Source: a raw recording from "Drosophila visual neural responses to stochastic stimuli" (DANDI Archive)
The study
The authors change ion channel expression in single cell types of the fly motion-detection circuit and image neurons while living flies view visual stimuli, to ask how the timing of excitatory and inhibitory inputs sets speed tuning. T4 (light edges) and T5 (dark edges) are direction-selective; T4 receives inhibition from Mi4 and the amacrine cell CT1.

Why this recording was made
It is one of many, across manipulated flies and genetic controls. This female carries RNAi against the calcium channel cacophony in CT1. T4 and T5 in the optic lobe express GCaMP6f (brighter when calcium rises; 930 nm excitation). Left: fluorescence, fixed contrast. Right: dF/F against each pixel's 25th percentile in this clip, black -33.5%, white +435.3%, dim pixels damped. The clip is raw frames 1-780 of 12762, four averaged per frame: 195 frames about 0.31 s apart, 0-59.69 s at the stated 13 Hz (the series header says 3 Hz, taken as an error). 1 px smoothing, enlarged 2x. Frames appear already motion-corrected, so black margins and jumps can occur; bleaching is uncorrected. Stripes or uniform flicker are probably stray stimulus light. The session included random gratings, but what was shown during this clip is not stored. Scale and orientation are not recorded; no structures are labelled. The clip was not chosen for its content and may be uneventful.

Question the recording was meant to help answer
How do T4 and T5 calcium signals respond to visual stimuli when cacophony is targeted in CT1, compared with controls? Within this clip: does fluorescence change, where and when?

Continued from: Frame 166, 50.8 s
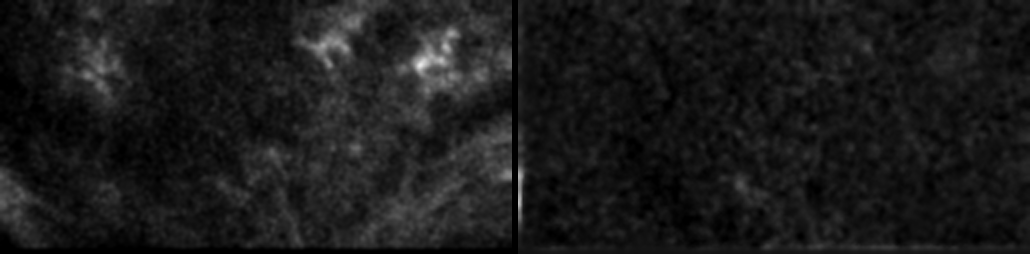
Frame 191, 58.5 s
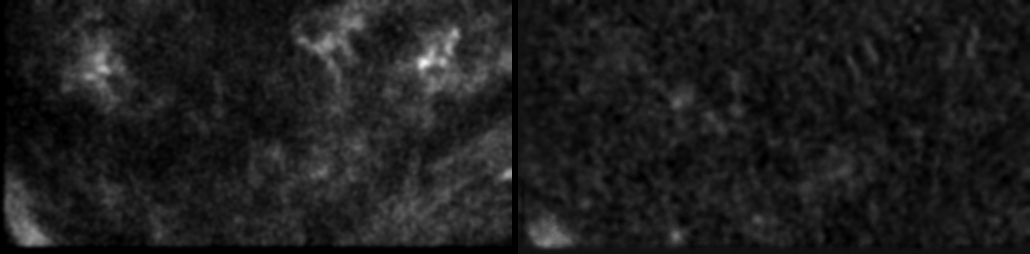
T4/T5 neurites stay near resting calcium for most of this interval. A short oblique process near the last event's opposite-side flank rises briefly at 51.1 s and is gone by 52.0 s. From then to 57.2 s the puncta, branched arbor and bundle keep their shapes while dF/F remains flat or slightly below baseline, so the labelled cells are in view but apparently not strongly driven.

The quiet ends weakly. From 57.8 s the corner tissue, the opposite-side strip and the middle neuropil begin to rise together, and by 58.5 s faint spots lie between the corner and the arbor, at the lower border and near the bundle. A sideways shift at 58.5 s leaves thin outlines beside the arbor, but it is small, lasts one step and comes after the rise has begun. A weak calcium rise is therefore more likely than movement, with a general increase in light also possible. Other flies of the study, controls included, also become active at about 57-58 s.

The corner's slow climb with the strip repeats the start of the episode at 8.3 s. Neither the silence nor the weak rise reveals CT1's contribution.

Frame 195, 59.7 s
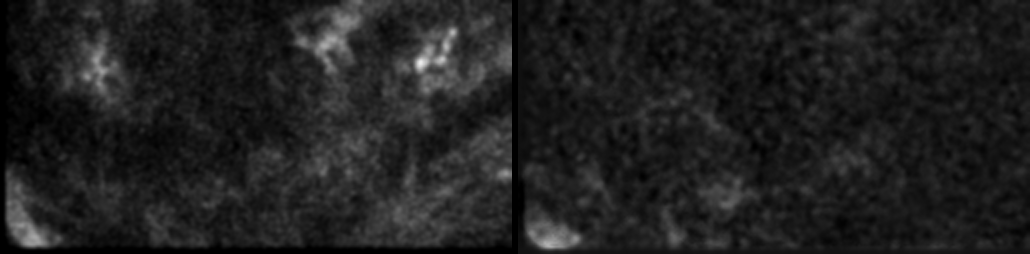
T4/T5 neurites near the lower border, between the corner tissue and the branched arbor, probably begin a weak calcium rise that is still under way when the clip ends. A faint diffuse signal at 58.8 s becomes a small patch by 59.4 s and remains there at 59.7 s, well below the strong transients at 14.2 and 32.9 s. A border focus nearer the arbor is visible at 58.8-59.1 s and weak by 59.4 s. Neighbouring columns driven at different times could produce this.

The arbor's movement outlines vanish by 58.8 s and its shape stays steady as these patches persist, so calcium deserves more weight than displacement. The corner tissue, the opposite strip and the middle neuropil hold a low plateau after their joint rise. Because they changed together, common drive or a small rise in background light are both possible, and thin lines along the crop edge still make the narrowest border signals unreliable. The puncta stay bright without responding. With no stimulus record, CT1's effect remains undetermined.

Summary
T4 and T5 dendrites compare excitatory and inhibitory inputs that arrive with different delays, so calcium rises most when an edge moves in the preferred direction. CT1 supplies part of that inhibition, and losing cacophony should weaken its release. In this clip, T4/T5 neurites rested near baseline between local, probable calcium transients. A border rise at 0.3 s accompanied a displaced opening plane, and a middle patch then faded slowly, halving by 7.7 s. Opposite-side neurites rose from 8.3 s, and activity passed between neighbouring groups at 12.0-12.9 s; part of that signal persisted until about 25 s. The puncta cluster surged at 14.2 s, cleared in place over about 2 s, and surged again at 32.9 s. Staggered events followed near the border and bundle (24.3-29 s), on the opposite side (33.5-37.2 s and beyond), and around the arbor and lower border (46.8-50.5 s). Quiet periods separated them, and a weak rise was under way from 57.8 s. Nearby arbors mostly kept their shapes, so movement explains little of the main events.

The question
Partly. Fluorescence changes locally, repeatedly and probably in response to what the fly saw. Five other flies, including two genetic controls, begin their bursts at nearly the same times after recording starts, close to 8-13, 24, 33-35 and, in most, 46-48 and 57-59 s, but in different patterns of tissue. A shared stimulus sequence explains this agreement better than chance activity or movement. The best single example is the puncta cluster, which surged twice and decayed in place while the arbor beside it held its form. The slow corner and border signals follow the opposite strip, not frame displacement, so they may be sustained activity, slow refocusing or both.

The movie does not answer how cacophony knockdown in CT1 alters T4 and T5 responses. The stimulus is not stored, T4 and T5 are not distinguished, and the controls share the overall timing, which says nothing about amplitude or speed tuning.

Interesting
1. Bursts occur at shared times across flies of different genotypes, and those near 12 and 34 s are generally stronger than those near 24 s. This suggests that the same visual events drive all of them. Confidence in the timing is high, in its cause moderate. The stimulus log would settle it.

2. Activity reached neighbouring groups in turn, but its direction reversed at 34.5-35.1 s, and at 48.3-49.8 s a chain began to rise before its flanks yet peaked after them. Several stimulus features or mixed direction preferences could explain this; confidence is low to moderate. Mapping receptive fields against the recorded stimulus would help.

3. The opposite strip and corner decayed over many seconds after both large episodes, far slower than the puncta. Sustained drive, slow calcium clearance or gradual refocusing could cause this; the slow decay is clear, its cause is not. Volumetric imaging with a calcium-insensitive red marker would separate these.

